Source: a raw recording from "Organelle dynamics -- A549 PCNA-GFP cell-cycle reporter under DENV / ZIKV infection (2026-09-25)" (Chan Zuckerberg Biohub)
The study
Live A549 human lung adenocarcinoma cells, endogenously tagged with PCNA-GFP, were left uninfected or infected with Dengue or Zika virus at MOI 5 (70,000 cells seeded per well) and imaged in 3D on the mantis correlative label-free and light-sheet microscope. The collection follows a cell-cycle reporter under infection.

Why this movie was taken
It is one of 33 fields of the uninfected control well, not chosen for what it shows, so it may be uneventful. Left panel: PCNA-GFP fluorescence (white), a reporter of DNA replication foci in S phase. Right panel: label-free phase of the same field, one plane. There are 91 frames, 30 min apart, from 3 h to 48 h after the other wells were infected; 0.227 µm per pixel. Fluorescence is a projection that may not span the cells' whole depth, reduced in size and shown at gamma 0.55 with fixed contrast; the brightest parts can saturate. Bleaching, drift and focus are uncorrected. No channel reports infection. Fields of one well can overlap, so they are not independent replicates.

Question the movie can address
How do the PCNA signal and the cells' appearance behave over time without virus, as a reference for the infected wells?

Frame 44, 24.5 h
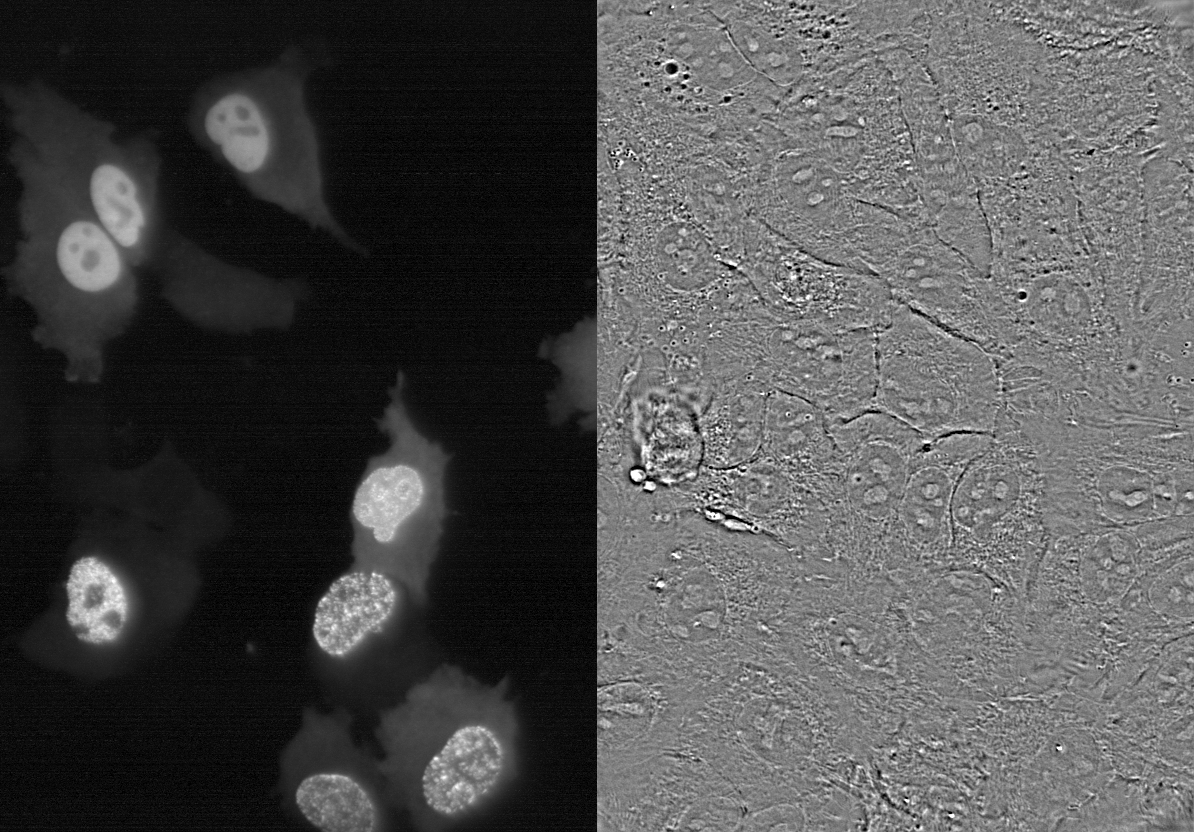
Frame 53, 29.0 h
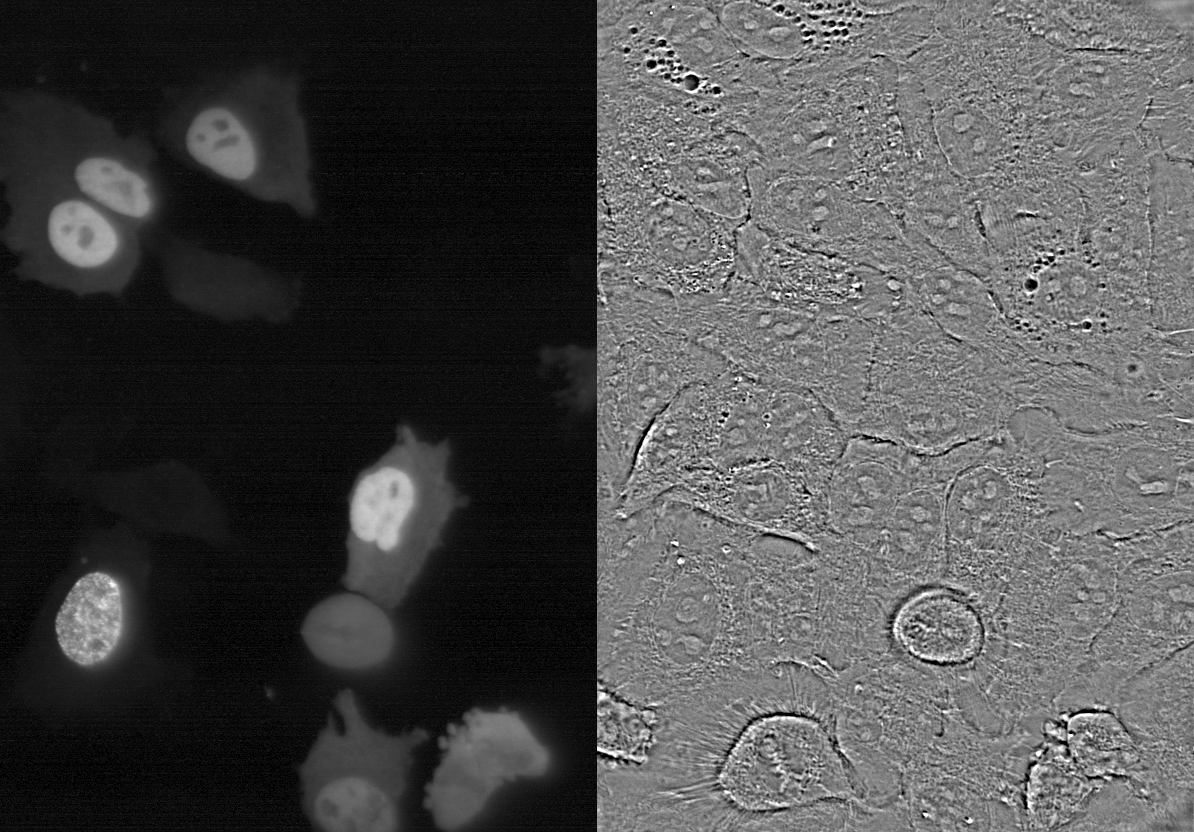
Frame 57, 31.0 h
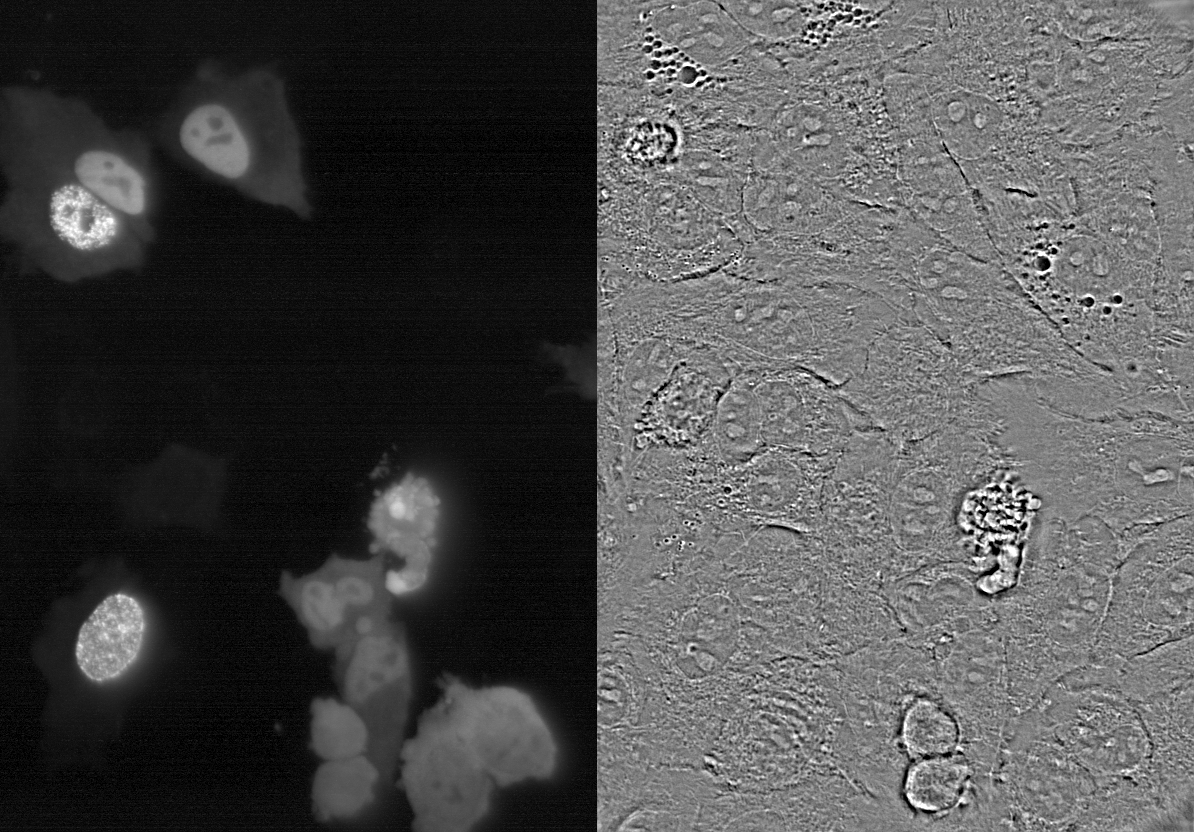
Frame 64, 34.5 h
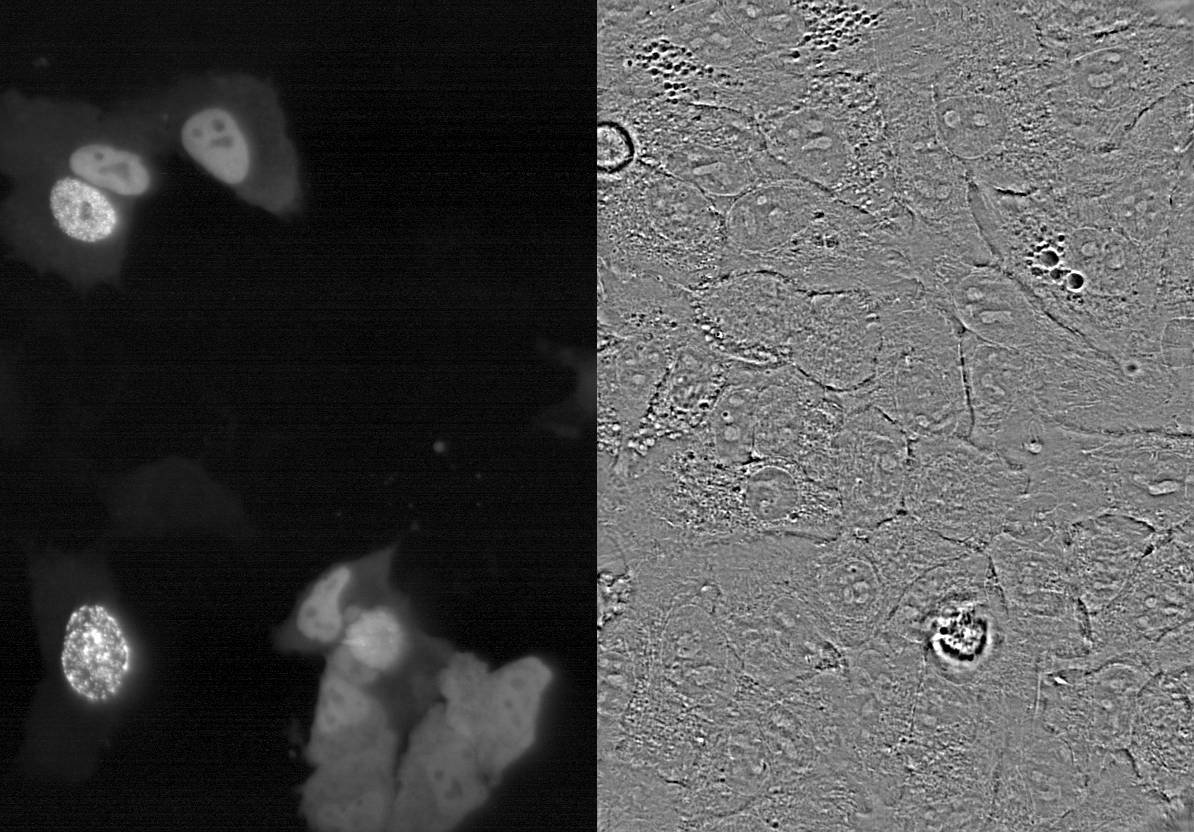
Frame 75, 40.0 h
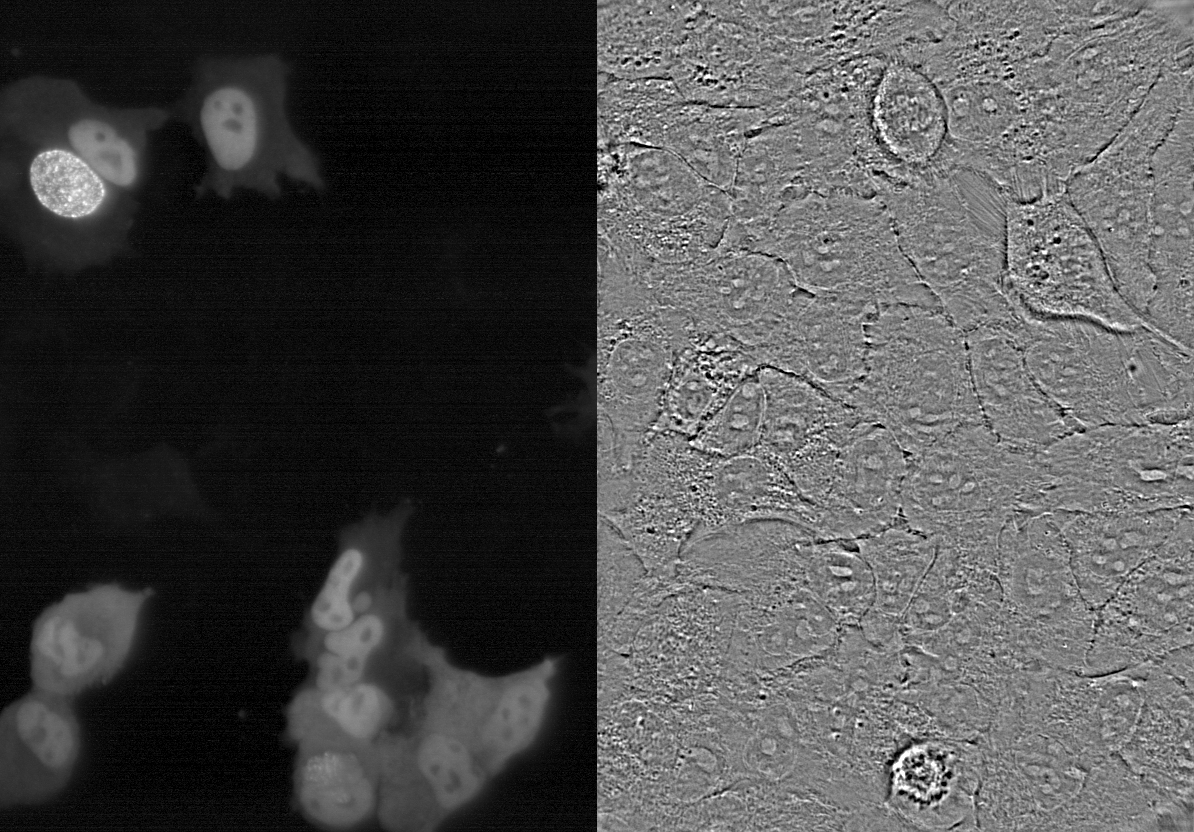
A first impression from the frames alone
A nuclear bud formed in S phase still holds bright PCNA after the main nucleus has finished, and a similar body appears in a daughter. Frames: a small PCNA-positive bud projects from the nucleus from about 21.5 h. At 27.0 h the main nucleus is nearly smooth while one intense spot remains in its indented edge. It disperses before the cell rounds. After division near 29.5 h one daughter has a separate small round PCNA-positive body, still present at 48 h. Established: micronuclei often replicate late or defectively and can missegregate. Inference: a bud or micronucleus replicated out of step, was carried through mitosis and kept enough import to hold PCNA for about 18 h. Unusually, the structure appears during interphase S rather than only at mitotic exit. Whether the mother's bud and the daughter's body are the same chromatin is not shown.

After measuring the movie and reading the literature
A mini-nucleus that finishes copying DNA late
In one uninfected lung cancer cell, a tiny bud beside the nucleus carried a bright signal, probably of DNA copying, in one image taken after the main nucleus had finished; a small body stayed there until the cell divided, and a similar one then appeared in one daughter cell.

What cannot be tested comes first: there is no DNA, lamin or EdU marker, no 3D stack and no chromatin tag through mitosis. So chromatin content, replication as the cause of the signal, and inheritance are inferences, in one cell.

The cell is a daughter of a division at about 5.5-6 h, enters S phase at about 13.5 h (f22) and divides at about 29 h (f53) in the uninfected well. Up to f37 no separate body is seen beside its folded nucleus. From f38 (21.5 h) a small round PCNA-positive projection appears at the edge. It exceeds every point of a distance-matched shell in 5 of the 7 frames f38-44; f42 and f44 are not distinguishable, and at f45-48 it merges with the nucleus.

At f49 the main nucleus has become smooth, yet a saturated compact patch sits in the notch, at least 2.3 times the nuclear median. Among 19 detected exits from S phase in six movies this is the only one with such a patch off the nuclear outline; scattered smaller last foci within the nucleus are common. The first reader says the structure disperses before rounding. Only the focus does. A smooth 2.1-2.4 µm body remains at f50-52, about twice its shell, and at f52 it is clear of the nucleus. This is the best evidence against an ordinary last focus in a fold.

A second S-phase bud, in C_2_0050, goes the other way: it has lost its foci by f78 while its nucleus still has strong late foci, then swells into a stalked smooth body. Late finishing is thus 1 of 2 buds followed, and no rule.

After division a round 3.2-4.4 µm body lies in one daughter from f55 to f91, with PCNA above cytoplasm and below its nucleus. That fits a micronucleus with partial import. It is wider than the mother's body, and PCNA disperses in mitosis, so new formation in that division is a fair rival. Birth of the bud in S phase is also not shown: an older micronucleus could have been hidden by projection.

Literature: PCNA foci timed in micronuclei against their nuclei, and re-formation of micronuclei over divisions, are in PMC6051344; interphase buds and their S-phase enrichment are in PMC2851613 and PMC3206950. No source paper exists. I judge this one spontaneous example of a known kind. Its value is as a caution: such bodies occur here without virus, so their presence in infected wells is not by itself a viral effect.

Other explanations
R1. Ordinary last late-S foci in a lobe or fold of the main nucleus (about 20%). For: late foci favour the nuclear edge, and residual foci are common at S exit. Against: in the other 18 detected S exits the largest bright patch is 25 px or less and within the nucleus, here 58 px and off the outline; a separate round body remains there at f50-52.

R2. PCNA recruited to damage or repair in a micronucleus (about 10%). For: micronuclear DNA is often damaged. Against: the spot follows S-like granules and is gone within 30 min. PCNA alone cannot separate this from replication.

R3. Debris, vacuole or cytoplasmic bleb. Unlikely for the mother's body, whose PCNA changes with S phase. Less secure for the daughter's body, which never shows foci.

R4. A body formed at the previous mitosis (f6-7) and hidden above or below the nucleus until f38, rather than born in S phase. As likely as budding (about 50%). For: most micronuclei form at mitosis, and the nucleus is folded and notched from G1 through early S. Against: no separate body is seen at f8-37.

R5. Daughter body formed anew in the f53-54 division (about 40%).

R6. Display or projection. Clipping hides the spot's true brightness and size, and projection could place an overlapping object or a nuclear fold at the edge. Neither creates a local bright spot beside a nucleus that stays at about 40%. Thirty-minute sampling limits the lag, not its presence.

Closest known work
Nearest: PMC6051344 (opened). Live PCNA-mCherry/H2B-GFP in RPE-1 micronuclei induced by Mps1/CENP-E inhibitors; times PCNA foci in each micronucleus and its primary nucleus (Fig. 2B, 49 cells). Most show limited or no replication, about 40% near-normal timing, usually slightly shorter. Photo-switched micronuclei are maintained as micronuclei in 71% of divisions. Same: reporter, paired timing, inheritance. Different: induced micronuclei, H2B marker, RPE-1. The text does not mention micronuclei finishing later; Fig. 2B could not be viewed and may show such cells. Left as new: at most one untreated A549 cell in which the bud or micronucleus finishes last.

PMC2851613 (opened in passages): H2B-GFP HeLa under low hydroxyurea; 43% (147/344) of buds arise in interphase long after mitosis; a few become micronuclei. No PCNA timing in the passages read.

PMC3206950 (opened in passages): buds most frequent in S phase, especially early S, in COLO 320DM; interphase micronucleation filmed.

Okamoto, Utani and Shimizu 2012, Mutagenesis (title seen only in a reference list; not opened): replication in lamina-positive micronuclei, never in lamina-negative ones.

Crasta 2012 (PMC3271137, could not be opened; cited in PMC6051344 for reduced or failed replication in micronuclei). That it also reports delayed replication is from memory.

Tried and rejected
Repeated frames: none among f30-91. Phase channel: the bud is not resolved, so phase does not help. Residual-spot detector: first version gave no output, second was too strict and missed f49, third finds it, and was then replaced by a count of S-exit events rather than frames, because the 501 smooth nucleus-frames of a check are not independent. Halo control of a check was noisy and partly adverse (f41, f43); replaced by the distance-matched shell of a check, which also leaves f42 and f44 undetected. Automatic tracking of the daughter body failed at f61-66 and f85-91. Drift and bleaching cannot explain a local spot that appears while the adjacent nucleus stays at about 40%.

